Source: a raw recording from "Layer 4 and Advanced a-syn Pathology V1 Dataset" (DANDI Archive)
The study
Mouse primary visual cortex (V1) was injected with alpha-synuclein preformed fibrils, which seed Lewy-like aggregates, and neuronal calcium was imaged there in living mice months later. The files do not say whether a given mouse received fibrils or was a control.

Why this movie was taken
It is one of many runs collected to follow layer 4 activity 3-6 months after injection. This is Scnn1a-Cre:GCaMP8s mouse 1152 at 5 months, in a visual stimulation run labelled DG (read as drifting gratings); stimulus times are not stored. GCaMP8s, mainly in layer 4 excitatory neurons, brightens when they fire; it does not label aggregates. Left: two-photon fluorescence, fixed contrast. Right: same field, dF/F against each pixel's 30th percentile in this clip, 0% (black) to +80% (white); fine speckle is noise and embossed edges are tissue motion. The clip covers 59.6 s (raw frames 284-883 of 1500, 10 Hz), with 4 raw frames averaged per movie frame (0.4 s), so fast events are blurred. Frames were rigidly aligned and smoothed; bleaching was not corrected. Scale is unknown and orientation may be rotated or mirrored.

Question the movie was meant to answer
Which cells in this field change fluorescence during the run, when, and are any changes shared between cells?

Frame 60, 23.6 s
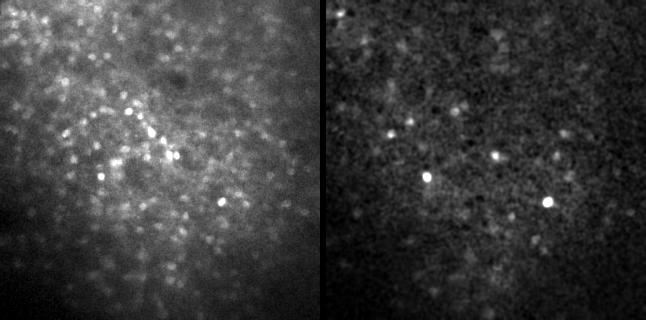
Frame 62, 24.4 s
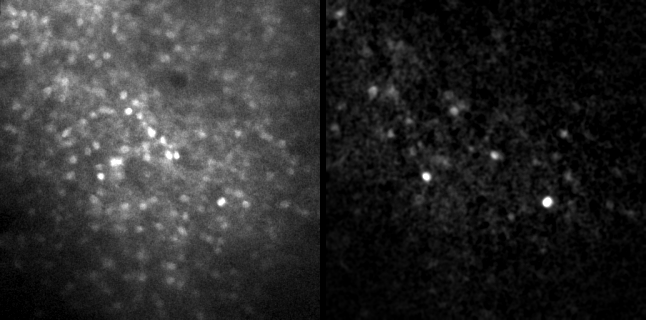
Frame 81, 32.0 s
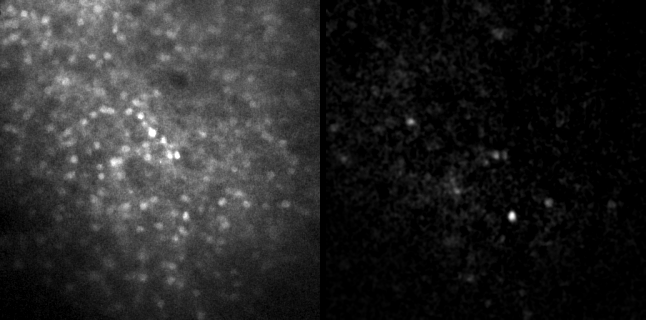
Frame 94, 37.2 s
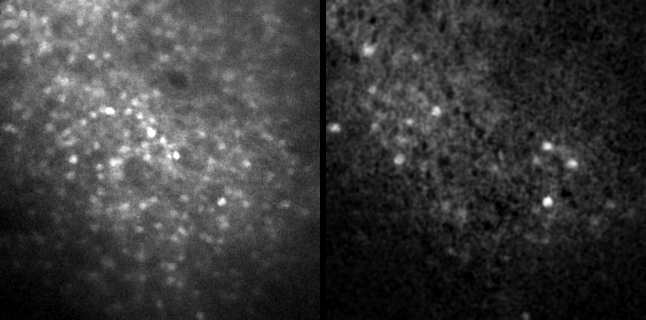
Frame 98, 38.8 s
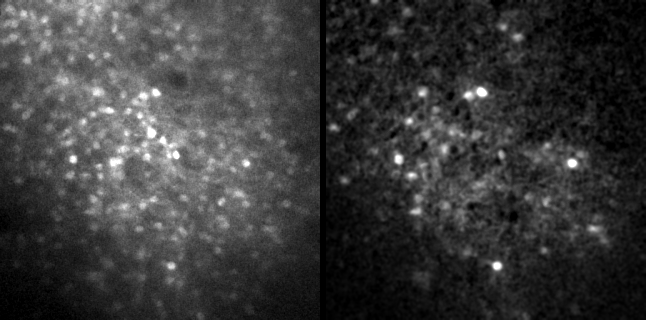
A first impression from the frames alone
The dominant member of a touching pair switches and stays switched. Both members light together at 20.4 s. The member on the chain side is then the brighter one through 22.0-30.4 s. At 32.0 s the two are about equal, and at 34.0-35.6 s the other member leads. The later weak signals at 40.0-41.6 s and 54.4-56.0 s also sit on that second member. Other cells keep their positions between these times, so sideways drift does not explain it. Inference: the partners may have different tuning, or one may adapt while the other is recruited. The main alternative is slow axial drift bringing the second of two overlapping cells into focus.

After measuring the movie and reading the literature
Two touching neurons take the lead in turn
Two touching nerve cells in mouse visual cortex (one pair, in one recording) were each the more active for a while, and similar hand-overs were scored in 53 of 124 close pairs across six recordings, about as often as in distant pairs, so the event looks ordinary.

First, what could not be tested: there are no stimulus times, no focal stack and no record of treatment. The cause of the event is therefore open. The finding is one pair, changing lead once, in one movie.

The event is in the pixels. Two bodies about 7 px apart are separated by a dark gap at rest, and demixing the dF/F panel puts one compact part on each. The chain-side cell, A, holds 72-93% of the pair's signal from 20 to 31 s, then 36% at 32.6-34 s and under 30% afterwards. Masks restricted to the outer sides keep the reversal.

The wording needs changing. A has one bout, about 16-34 s, that fades over several seconds. B fires brief transients during it, a large one at 32.8 s, and later ones as large as its first. B is also the brighter body for most of the first 12 s. What ends is A's bout.

I first took most fast events as shared. Outer-side masks narrow this: 2 of 5 tested events are clear in both cells, and the rest are small or mainly B. Spill and neuropil probably explain part of the remainder.

Axial drift is unlikely. B's floor rises by about a quarter, and there is a small sideways shift near 31 s, but A's floor returns and the surroundings keep theirs (median ratio 1.01). Quiet pixels show no change from 20 to 34 s; their dips come later. Very mild defocus would escape this test.

The best reading is two neurons with different slow envelopes and some coincident events. Different tuning, adaptation or state may set them; this is inference.

The event looks ordinary. With a valley required between bodies, 53 of 124 near pairs and 827 of 2147 far pairs pass the same score, across six movies from four mice. Of four near examples plotted, three were clear. Two results lean the other way: near pairs beat their own shift null in 20 of 124 cases against 214 of 2147, and this pair's score occurs in 3.8% of its own shifts. The pair was chosen after viewing, and near pairs alone suffer optical overlap, so I give these little weight.

Averaging, smoothing and the dF/F baseline blur order and sharing, but the reversal is also in the fluorescence panel.

The record does not report it and no source paper was found. The nearest opened paper, PMC4974656, reports tuning diversity among nearby V1 cells; PMC6971207 reports within-session adaptation of layer 4 somata. Only this example is new, and I score it low.

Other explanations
1. Slow axial drift (about 5-8%). No focal stack exists, so the decisive test cannot be run. For: B's floor above the ring rises from 150 to 192-194; a residual shift of about 0.3 px appears near 31 s; unmasked surround block correlation is 0.95 between 4-8 s and 20-24 s, though that includes active pixels. Against: A's floor returns (119, then 118 and 122); median late/early ratio of 48 surrounding structures 1.01, and B's 1.24 lies within their 5-95% range of 0.80-1.34; 87 structures change by a median ratio of 0.97 across 32 s; silent-pixel correlation of adjacent 4 s blocks is 0.985-0.987 from 20 to 34 s and dips only at 36-42 and 52-56 s (0.979-0.983), after the change. The measure sees motion (0.976 for 0-2 s) but would miss mild defocus (0.997 for 0.8 px blur).
2. Lateral motion (<2%): up to 0.5 px changes mask means by at most 8 of about 430 units.
3. One soma with a moving outline (<1%): checks.
4. Clipping or dF/F baseline making the reversal (<5%): it appears in both panels.
5. Optical crosstalk or common neuropil making part of the apparent sharing (about 50% for the smaller events at 23.6 and 38 s): fast correlation falls from 0.50 (NMF) to 0.17-0.34 in outer masks, with shift fractions 0.000, 0.023, 0.061 and 0.008, and A correlates 0.10-0.15 with an empty control patch.
6. Competition between the cells, or a fibril effect (<5%): no evidence; after 34 s the NMF traces correlate positively (0.62) and treatment is unknown.

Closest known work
PMC4974656 (opened at selected passages) is the nearest: mouse V1 pyramidal cells imaged singly show substantial tuning diversity on top of weak clustering (length constant about 40 um), so neighbours can share some responses and differ in others. Differs: layer 2/3, tuning maps, no time course of pair dominance.
PMC6971207 (opened at selected passages): layer 4 principal neurons in V1 (Scnn1a-Cre) show reduced somatic transients and strong within-session adaptation to a familiar phase-reversing grating. Differs: stimulus, population measure, no touching pairs.
PMC8643497 (opened at selected passages): layer 2/3 of S1 after striatal fibrils, higher pairwise correlation during whisking only. Differs: area, layer, injection site, no such pairs.
PMC5519560, PMC5078743, PMC4040453: only abstract openings seen.
Left as new: only this one example pair.

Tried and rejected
The first crop missed the pair and the first registration call failed; neither is used. Rejected as full explanations: one moving soma, lateral shift, joint step in resting brightness, global fading (mean field 139.8-148.4), repeated frames (none). A broader claim that all fast events are shared was narrowed after outer-side masks. Near against far pairs by movie, first version without valley test: 0.21/0.25, 0.08/0.25, 0.46/0.35, 0.17/0.45, 0.35/0.39, 0.57/0.58. Processing: averaging 4 raw frames hides order within 0.4 s and can make near-simultaneous events look simultaneous; smoothing adds spill between the cells; the per-pixel 30th-percentile baseline understates the brighter B; the 59.6 s excerpt limits 'stays switched' to about 27 s. None would create the reversal itself, which is also in the raw panel.

